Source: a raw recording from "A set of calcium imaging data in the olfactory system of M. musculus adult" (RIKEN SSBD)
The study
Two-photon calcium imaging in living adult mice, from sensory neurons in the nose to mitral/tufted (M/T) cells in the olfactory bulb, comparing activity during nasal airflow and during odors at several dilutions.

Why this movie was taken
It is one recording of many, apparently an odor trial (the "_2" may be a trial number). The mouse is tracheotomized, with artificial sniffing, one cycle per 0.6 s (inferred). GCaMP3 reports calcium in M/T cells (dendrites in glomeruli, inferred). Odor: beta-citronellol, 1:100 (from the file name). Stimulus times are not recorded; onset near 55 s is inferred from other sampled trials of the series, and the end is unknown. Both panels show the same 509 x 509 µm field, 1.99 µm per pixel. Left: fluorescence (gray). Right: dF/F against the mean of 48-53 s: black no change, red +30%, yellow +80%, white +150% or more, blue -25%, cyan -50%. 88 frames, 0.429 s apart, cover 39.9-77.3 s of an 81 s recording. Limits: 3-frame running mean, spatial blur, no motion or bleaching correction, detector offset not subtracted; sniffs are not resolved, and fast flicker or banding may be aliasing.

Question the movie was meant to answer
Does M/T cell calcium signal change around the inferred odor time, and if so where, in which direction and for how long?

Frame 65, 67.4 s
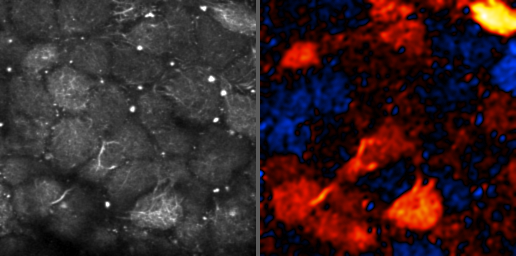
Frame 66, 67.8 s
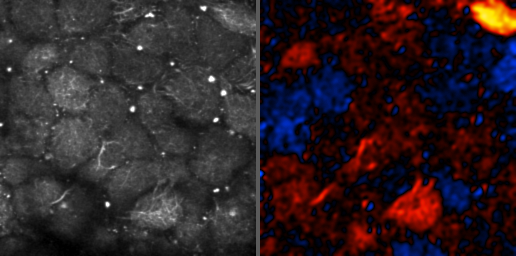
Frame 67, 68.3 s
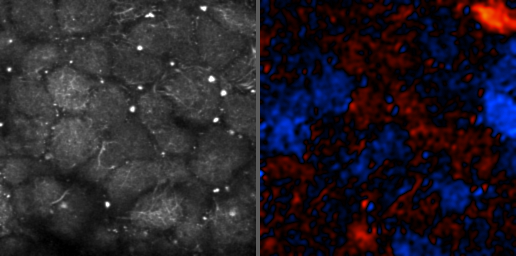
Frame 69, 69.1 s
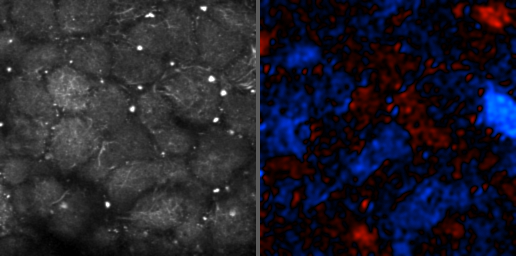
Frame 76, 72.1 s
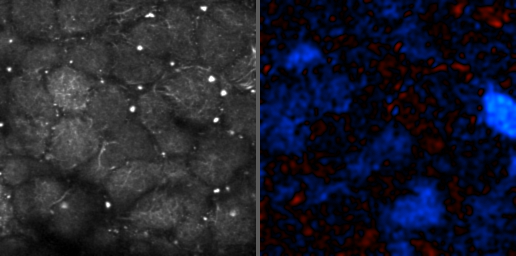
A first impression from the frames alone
The dendrite-like processes most elevated during the odor are the most depressed just after it. Seen in the close-ups: the sites on the central process that exceed their surroundings at 58-67.8 s become the deepest below-reference spots of that glomerulus at 68.7-71.7 s. The lower-left process also goes below reference while the glomerulus around it is near reference. The sign change takes about 1 s. Earlier notes describe the persistence but not this matched undershoot. Inference: one or a few M/T cells may fire most and then lose most ongoing activity, which would suggest a cell-specific component such as afterhyperpolarization or dendritic inhibition on top of glomerular adaptation. A simpler option is that a bright in-focus process is less diluted by background, so changes of both signs look larger.

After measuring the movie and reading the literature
Dendrite branches diverge after an odor ends
In one scent-processing unit of a mouse's olfactory bulb, part of a bright branched nerve process dipped below its resting level when an odor ended while another part, just as bright during the odor, dipped less or not at all, in all three trials of the same field.

What is missing comes first. Nothing here identifies a cell: there is no z-stack, sparse label, electrical recording or odor-free trial, and activity correlations did not separate two cells (shaft-base r 0.56-0.75). All three trials show one field.

During beta-citronellol several glomeruli brighten for about 12 s, then fall, some below their pre-odor level. The first reader saw that the dendrite-like processes brightest during the odor were darkest just after. I registered the gray frames, undid the display gamma, and traced processes and surrounding tissue separately.

Half of the claim holds, in 3 of 3 trials. The base and lower arm of the central process rise by 59-78 units and sink 7-15 below reference; the lower-left process rises by 70-73 and sinks 10-13. Residual shifts, at most 0.12 pixel, are too small to produce this.

Half fails. The shaft and upper arm of the same process rise about as much, but return to about rest in trials 1 and 3 and dip modestly in trial 2, the reported movie, where the shaft matches its neuropil (-4.9 vs -4.3). They also differ during the odor: the base adapts slightly, the shaft ramps and falls 0.3-0.4 s later. Because I had drawn the segments after seeing the post-odor maps, I split process pixels by odor kinetics in two trials and tested the third: the slow half undershot less in 3 of 3 (2.5-8.3 against 7.2-13.8 units). A repeatable drift could still contribute.

The cell-specific reading is weakened. Relative to the plateau, the dip of base and lower arm equals the adjacent neuropil's (0.12-0.25 against 0.13-0.20): the reader's own refuting condition, a brighter scaled copy. Across the field 8 of 14 ridge pieces were deeper than their flank in absolute terms in every trial, but only 1 of 14 relative to its odor response. The lower-left process exceeds its glomerulus about threefold (0.15-0.20 against 0.04-0.06), but its nearest responding flank in only 2 of 3 trials. An excess there is possible; afterhyperpolarization or dendritic inhibition is untested.

My reading of the central pattern, which is inference, is that branches of two sister mitral/tufted cells overlap (about 45%). One cell with different calcium handling along its dendrite is the main rival.

Sister-cell diversity is known from somata and spikes (PMC6597857; PMC5890244). What is left as new is branch-level divergence at odor end in one glomerulus. I found no report of it in open papers; the likely source, Iwata et al. 2017, could not be read.

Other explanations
1. Scaled copy: an in-focus process is less diluted, so both signs look larger. For: base and lower arm ratio equals neuropil's; 8 of 14 ridge pieces deeper than flank in absolute dF but 1 of 14 in ratio; F0 correlates with post dF, r -0.51/-0.63/-0.33. Against: shaft and upper arm; less clearly the lower-left process (2 of 3). About 70% for base + lower arm, 15% for everything.
2. One cell with compartmental differences (local dendritic inhibition, slower calcium clearance in a thick shaft). For: shaft-base residuals correlate (partly adjacency); slow clearance would delay the fall and hide a dip. Against: the slow ramp at onset must be explained too. 35%.
3. Motion or focus change. For: shaft is the most shift-sensitive segment, and a repeatable drift (the same direction in all trials) would repeat too, also in held-out tests. Against: residual shift at most 0.12 px, 10-13 unit difference, wide-mask test, gradient and defocus covariates keep the segment difference (+3.9/+1.0/+4.6 vs -8.8/-8.2/-5.1), divergence already at onset. 10%.
4. Bleaching or drift of reference. Against: should hit shaft (F0 77-87) at least as much as base (75-78). Under 5%.
5. Afterhyperpolarization or dendritic inhibition of the most active cell: not needed centrally, open and untestable at the lower-left process. 15%.
6. Two sister cells (best reading): 45%.
Rivals are not exclusive.

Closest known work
Nearest opened: PMC6597857 (passages read): artificial inhalation, two-photon imaging; sister cells of one glomerulus differ in timing, neuropil is the sum, suppression shows only with baseline activity. Differs: inhalation-linked, somata, no odor-offset dip. 
PMC5890244 (passages read): sister M/T cells of one glomerulus give diverse excitation and inhibition; spikes, first sniff only.
PMC3578271 (passages read): OFF and inhibited juxtaglomerular cells; offset excitation in local cells.
PMC3610170 (passages read): GCaMP2 M/T glomerular signals, sniff bursts at offset; whole glomeruli.
PMC7378796, PMC13116878: context. PMC6397952: one Methods passage only; concentration-change cells by its abstract. PMC8059884: abstract opening only.
Left as new: only that branches within one glomerulus differ at odor end, in one example.

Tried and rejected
Odor rise as pixel predictor of undershoot: weak centrally (r -0.20/-0.43/-0.18), -0.34/-0.39/-0.59 lower-left. Cell assignment by residual correlation: shaft-upper arm 0.60/0.57/0.59 and base-lower arm 0.53/0.41/0.54, but shaft-base 0.68/0.75/0.56, so no separation. Lower-left process and central base as one cell: r -0.57/-0.01/0.20, no support. Process-specific undershoot as a general rule: 1 of 14 ridge pieces. In T2 the shaft dips as much as its neuropil (-4.9 vs -4.3), so its contrast is weakest in the very movie reported. A check failed on syntax and was rerun. Detector offset could not be subtracted; absolute dF and post/odor ratios do not depend on a constant offset, apart from clipping. Excerpting and averaging: a 3-frame mean blurs timing by about 0.4 s and cannot create opposite branch behavior; spatial blur mixes neighbors and would reduce it.

